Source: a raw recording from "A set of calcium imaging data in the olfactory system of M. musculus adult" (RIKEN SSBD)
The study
The authors use in vivo two-photon GCaMP imaging of sensory neurons, their axon terminals in olfactory bulb glomeruli, and mitral/tufted (M/T) cells, comparing activity during nasal airflow and during odors at several dilutions.

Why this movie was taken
It is one trial of a series comparing continuous with periodic (artificial sniff) airflow for different odors. It films the olfactory bulb of a living adult mouse, M/T cells (dendrites in glomeruli, inferred); the GCaMP variant is not recorded. From the file labels: 'Hex' (hexanoic acid or hexanal) 1:100, continuous airflow in place of sniff pulses; the odor itself may be pulsed. Stimulus times are not recorded; onset at about 54 s is inferred from other sampled trials. Both panels show the same 509 x 24 µm strip, 0.66 µm per pixel. Top: gray fluorescence, fixed contrast. Bottom: dF/F against the mean of 47-52 s, with 4 µm blur: black no change, red +30%, yellow +80%, white +150% or more, blue -25%, cyan -50%. 207 frames, 0.106 s apart, each the mean of 3 scans, cover 47.0-68.8 s of a 76 s recording. No motion or bleaching correction, so tissue shifts can mimic signal changes.

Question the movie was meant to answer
Does fluorescence along the strip change during the odor trial under continuous airflow, and if so where, when and in which direction?

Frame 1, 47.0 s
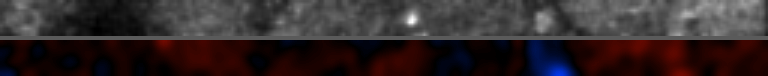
This strip crosses the glomerular layer of a living mouse's olfactory bulb, where each glomerulus gathers the axons of sensory neurons expressing one odorant receptor. Those axons release glutamate onto the dendritic tufts of mitral and tufted (M/T) cells, the presumed source of the GCaMP signal here. Depolarization opens calcium channels and NMDA receptors in the tufts, and the calcium that enters brightens GCaMP. Periglomerular and short-axon cells provide inhibition, so an odor can excite some glomeruli and suppress others. Sensory neurons also respond to airflow itself in other work, so M/T cells under continuous flow may already be driven and have room to fall as well as rise. The trial asks which way the 'Hex' odor pushes them without sniff-like pulses.

The tissue now appears to be in its pre-odor state, about 7 s before the inferred onset. Diffuse neuropil, probably intermingled dendrites, fills most of the strip, with darker gaps that may be vessels or glomerular borders and one compact bright spot, possibly a soma or a dendrite in cross-section. Calcium lies close to the baseline mean, slightly above it in many regions. The one clear deficit hugs a dark oblique gap, so a small tissue shift is as likely as suppressed activity.

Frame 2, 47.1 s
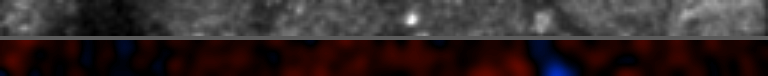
The bulb stays in its pre-odor state, and no glomerulus shows a response across this 0.1 s step. The faint rises and dips along the neuropil trade places from one frame to the next, including a weak rise beside the oblique gap. That looks more like photon noise, perhaps with small spontaneous fluctuations, than a calcium transient shared by a glomerulus's dendrites.

Two features persist. The deficit stays along the oblique gap, so it is not single-frame noise. It lies on the lower edge of the bright body bordering the gap, possibly a process of that cell, while the body and gap keep their lateral positions to within about 0.2 µm. A sideways shift is therefore unlikely, leaving lower calcium in that structure or a slight change in depth. Much of the neuropil also remains slightly above the 47-52 s mean, which could reflect calcium still settling from earlier activity, or bleaching. The compact bright spot holds steady.

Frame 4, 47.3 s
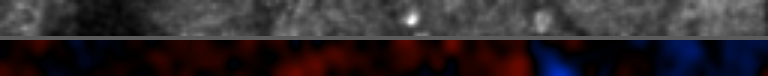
The bulb is still in its pre-odor state, but the brighter neuropil beyond the oblique gap, possibly part of a separate glomerulus, slips from slightly above its baseline to slightly below it. The dip starts faintly and then broadens over about 0.2 s. That makes it more coherent than the earlier speckle, though still weak. If it is neural, M/T dendrites there may be clearing calcium after a small spontaneous or airflow-driven burst, or receiving a little less drive. A slight movement of the tissue in depth, from breathing or pulse, could do the same, and only persistence would separate these.

Neuropil on the other side of the gap stays mildly raised, most clearly right beside it, while the deficit along the gap persists. A paired rise and fall across one border can come from displaced tissue, but the bright body and gap still hold their lateral positions, so separate fluctuations in the two structures are at least as likely. The split between regions also argues against uniform bleaching as the sole cause of the earlier raised signal. The compact bright spot does not change.

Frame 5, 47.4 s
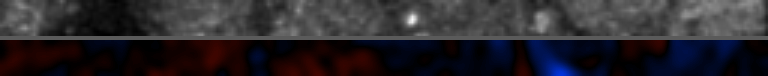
The bulb remains in its pre-odor state, but the neuropil between the compact bright spot and the oblique gap now slips from slightly above baseline to slightly below it, while neuropil on the far side of the spot mostly stays mildly raised. The fall is only about 6% in 0.1 s, not much larger than this region's ordinary frame-to-frame wander. Noise, a slight shift in imaging depth, or a small real decline in M/T dendritic calcium would all look like this, and the speed alone does not exclude a calcium signal.

Beyond the gap, the earlier dip breaks up, with one patch back above baseline, which weakens the case for suppression of a whole glomerulus. The rise beside the gap also fades while the deficit along it persists, so the two do not behave as opposite sides of one displaced border. No odor-like response is visible.

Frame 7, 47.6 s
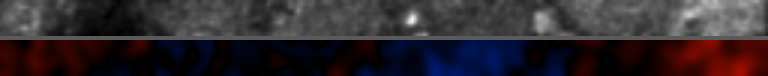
The M/T dendrites in the bright neuropil at the far end of the strip, beyond the oblique gap, probably begin a spontaneous or airflow-driven calcium rise, well before the inferred odor onset. Their signal climbs from slightly below baseline to mildly above it, then to a clearer but still modest rise of about 13% that largely fills this bright patch. Growth over about 0.2 s, a fairly sharp border and weaker change next door suit shared input to one glomerulus, with GCaMP reporting calcium entry faster than its clearance.

Movement in depth remains an alternative, but the patch's own texture and the landmarks around the gap stay in lateral register to within about 0.3 µm. The deficit along the gap shrinks and then almost disappears over the same interval, as the edge of the bright body brightens, so it was temporary; calcium returning to that structure explains it without displacement. Neuropil between the compact bright spot and the gap dips further and more evenly, from either a depth shift or reduced drive. Whether the far patch's rise decays or recurs will help decide.

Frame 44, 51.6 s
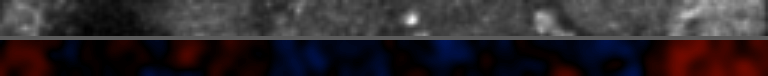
The bulb is still in its pre-odor state, but it is not silent. A narrow structure bordering the far patch flashes to about +30% at 50.7 s, rising within 0.2 s and fading to a few percent by about 51.0 s. Confined to a strip roughly 15-20 µm wide, this is probably a spontaneous calcium transient in a dendrite bundle or cell at the glomerular edge, the clearest such event so far.

M/T dendrites in the far patch fluctuate rather than holding a lasting response. Their signal sinks to about -12% and recovers to a modest +9% within about half a second, one of several swings spaced irregularly at about 0.6 to 1.2 s. Weak rhythmic M/T drive, from airflow or breathing, is the likelier cause. The patch's texture brightens with its mean and stays in place, and neither the compact spot nor the bright body swings with it. A small depth change is not excluded.

The deficit along the oblique gap also returns and vanishes, but on its own slower schedule, so its match with this peak is probably coincidence. Any odor response must clearly exceed or outlast these swings.

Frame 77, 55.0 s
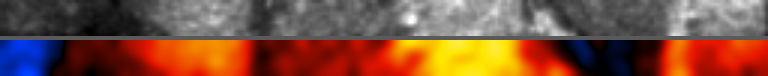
The bulb is now responding, very probably to the odor, with glomeruli taking turns and moving in opposite directions. M/T dendrites just beyond the oblique gap lead slightly at 54.5 s, peak near +45% at 54.6 s, and return to about baseline by 55.0 s. A glomerulus before the compact spot climbs almost with them but peaks about 0.1 s later, near +75% at 54.7 s, before mostly fading. The far patch crests near 54.9 s. Dendrites between the spot and gap climb later still and are now strongest, near +80%, as the dimmer neuropil toward the opposite end also reaches its crest near +50%. Beside that neuropil, the end-most region starts to fall at 54.7 s and is down about 20%. The bright body beside the gap and its edge also brighten.

Sharp, stationary glomerular borders and changes beyond the earlier swing rule out movement as the main cause. Receptor sensitivity probably sets who fires first, with periglomerular and short-axon inhibition perhaps delaying some glomeruli and suppressing the end region's ongoing activity.

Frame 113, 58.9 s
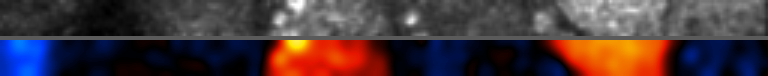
Under sustained odor, the M/T network repeats an ordered rhythm that now has two dominant glomeruli. M/T dendrites beyond the oblique gap peak above +80% at 58.3 s, fall almost to baseline by 58.7 s and rise again at 58.9 s. The glomerulus before the compact spot peaks almost 0.1 s later and never empties fully. This cycle began with the first response, so the early declines near 55 s were its first troughs.

The glomerulus between spot and gap, strongest at 55.0 s, now barely participates, and the dimmer neuropil, which crests last in each cycle, has shrunk from about +50% to about +10%; both suggest adaptation or growing lateral inhibition. The end-most region stays suppressed at every phase. Compact bodies beside the before-spot glomerulus, probably juxtaglomerular somata, have brightened and hold calcium through its troughs, fitting slower clearance or sustained firing.

After a first interval near 0.7 s, the peaks recur every 0.60 s, varying by only a few hundredths of a second. Such regularity favors an external clock, probably pulsed odor at the artificial-sniff interval used elsewhere in this series, over breathing or intrinsic bursting. The far patch, irregular before odor, is now locked to the same beat.

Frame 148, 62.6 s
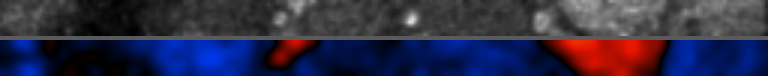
The odor-driven rhythm has ended, and the M/T network is in an after-response that differs between glomeruli, probably because odor delivery stopped. The last cycle peaks at about 60.2 s; by 61.0 s every glomerulus that had been cycling lies below baseline, including the one beyond the gap at about -14%. That glomerulus then rises alone from 61.3 s, reaches about +35% by 61.6 s, holds for roughly 0.7 s and eases to +20 to +30%, with no 0.6 s beat. Because it first emptied, this is a new, delayed excitation rather than leftover calcium: probably an offset or rebound response as inhibition lifts, or a receptor responding to falling concentration. Offset and rebound responses are known in juxtaglomerular neurons [PMC3578271].

M/T dendrites before the compact spot instead stay slightly below baseline. The end-most region remains near -22% until 61.4 s, then recovers to about -10%, fitting inhibition lifting. The dimmer neuropil falls to about -15% within 0.5 s of the rhythm's end, too abruptly for bleaching, which suggests after-inhibition or lost drive. The putative juxtaglomerular somata stay raised and fade slowly after their neighbouring dendrites quiet, supporting slower clearance or sustained firing there.

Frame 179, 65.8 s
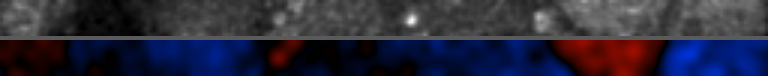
The M/T network is recovering from the odor, but not all of its glomeruli recover together. The glomerulus beyond the oblique gap still holds calcium at about +10 to +15%, down from roughly +20 to +30%, with only a small ripple. Such a slow decline suggests that the delayed excitation there is tapering over seconds, perhaps sustained by lingering odor or recurrent glomerular excitation. Slow calcium clearance alone fits poorly with its earlier fast troughs.

M/T dendrites before the compact spot have returned close to baseline, so their undershoot was temporary and bleaching cannot be its main cause. The end-most region reaches baseline at about 64.7 s, hovers there and ends slightly above it, supporting release from odor-evoked inhibition. The dimmer neuropil is recovering more slowly, from about -15% to -10%, which again suggests fading after-inhibition rather than bleaching, and the neighbouring somata keep fading.

The far patch again swings between slightly above baseline and about -15%, without the regular 0.6 s beat. Weak airflow or breathing-related drive could explain that; no strong odor-like cycle has returned.

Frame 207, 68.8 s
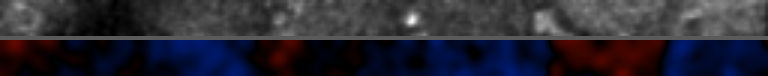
The M/T network has nearly settled by the end of this record, roughly 14 s after the inferred odor onset. The glomerulus beyond the oblique gap wanders between about +7 and +19% and ends near +7%, so its delayed excitation has almost run out. M/T dendrites before the compact spot stay near baseline, and the neighbouring somata are only mildly raised. The dimmer neuropil briefly regains baseline near 67 s and ends about 6% low, a gradual recovery that bleaching cannot produce. Dendrites between spot and gap stay about 5 to 10% low, from reduced drive or some bleaching.

The far patch swings again, to about +11% at 66.9 s and +17% at 67.5 s, then to a weaker crest near 68.3 s before slipping just below baseline. These crests are irregular and resemble its pre-odor fluctuations, not the odor beat. Its texture brightens in place along with its mean, so returning weak M/T drive, perhaps from airflow or breathing, explains it better than sideways movement; a depth change is not excluded.

Continuous flow therefore did not prevent rhythmic, glomerulus-specific excitation and suppression. The even 0.60 s beat points to pulsed odor, although no stimulus record confirms it.

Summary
In the olfactory bulb, sensory axons excite M/T dendrites within glomeruli while local interneurons can inhibit them, and GCaMP reports the resulting calcium. From 47.0 to about 54.4 s, the strip showed only weak, irregular fluctuations and one brief local flash at 50.7 s. At 54.5 s the glomerulus beyond the oblique gap led slightly, followed within 0.1 s by the one before the compact spot, then by the far patch, the dendrites between spot and gap and the dimmer neuropil. The end-most region began falling at 54.7 s. About ten cycles followed until 60.2 s, spaced 0.60 s apart after a first interval near 0.7 s; two glomeruli came to dominate, with peaks up to 0.1 s apart.

The kymograph, sampled in the end-most region, adds that its suppression developed within about 0.4 s, held near -25 to -30%, weakened from about 60.7 s and ended near 64.8 s. By 61.0 s the cycling glomeruli had all dropped below baseline. The glomerulus beyond the gap then rose alone from 61.3 s to about +35% and faded slowly to 68.8 s. The one before the spot recovered by about 63.6 s.

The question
Yes: fluorescence changes strongly during the presumed odor period, in both directions and by glomerulus. Frames from 54.5–55.0 s show excitation beyond the gap, before the spot and, more transiently, between them, with suppression in the end-most region. Frames at 58.3–58.9 s show rhythmic excitation reaching above +80%; the kymograph shows sustained suppression. Frames at 60.9–61.6 s show an undershoot and then a delayed rise in one glomerulus, and 62.6–68.8 s show uneven recovery.

The movie answers where, when and which direction clearly for these large changes. Onset is inferred and no odor-free trial is shown, but a repeat of this odor gives the same sequence 0.7 s later, while ethyl hexanoate drives the between-spot-and-gap glomerulus throughout and hardly excites the one beyond the gap. Odor is therefore very probably the cause. The dimmer neuropil's abrupt late drop and recovery do not fit bleaching. Weak changes in the far patch and along the gap occur without sideways movement; depth changes remain possible.

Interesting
1. The end-most region's suppression starts almost with the first excitation and shows little of the 0.6 s rhythm. In periodic-airflow trials this region follows each air pulse before odor and largely stops during it, so lateral inhibition may silence M/T cells that airflow keeps active, or odor may reduce their sensory input. I am confident of the drop, not its cause. Imaging sensory terminals there, stopping airflow before odor, and blocking GABA receptors would separate these.

2. Two glomeruli cycle in a fixed order despite continuous flow. The 0.60 s interval, steady to a few hundredths of a second, matches the artificial-sniff interval and recurs in other trials with their own onset times, so odor is probably delivered in pulses; breathing or intrinsic bursting is less likely. Receptor sensitivity or local circuitry could set the lag. I am confident of the rhythm and of the small lag, which recurs in the repeat trial. Recording respiration and odor concentration, and varying pulse rate, would test this.

3. After the rhythm, one glomerulus undershoots and recovers while another undershoots and then rises for seconds. The same delayed rise appears in the repeat and, later, under periodic airflow. It may be an offset or rebound response, as described in juxtaglomerular neurons [PMC3578271], or a change in sniffing at odor offset, which can produce apparent responses in awake mice [PMC3610170]. I am confident of the contrast and that it is neural. Imaging terminals and M/T dendrites together, with measured odor washout and respiration, would test it.

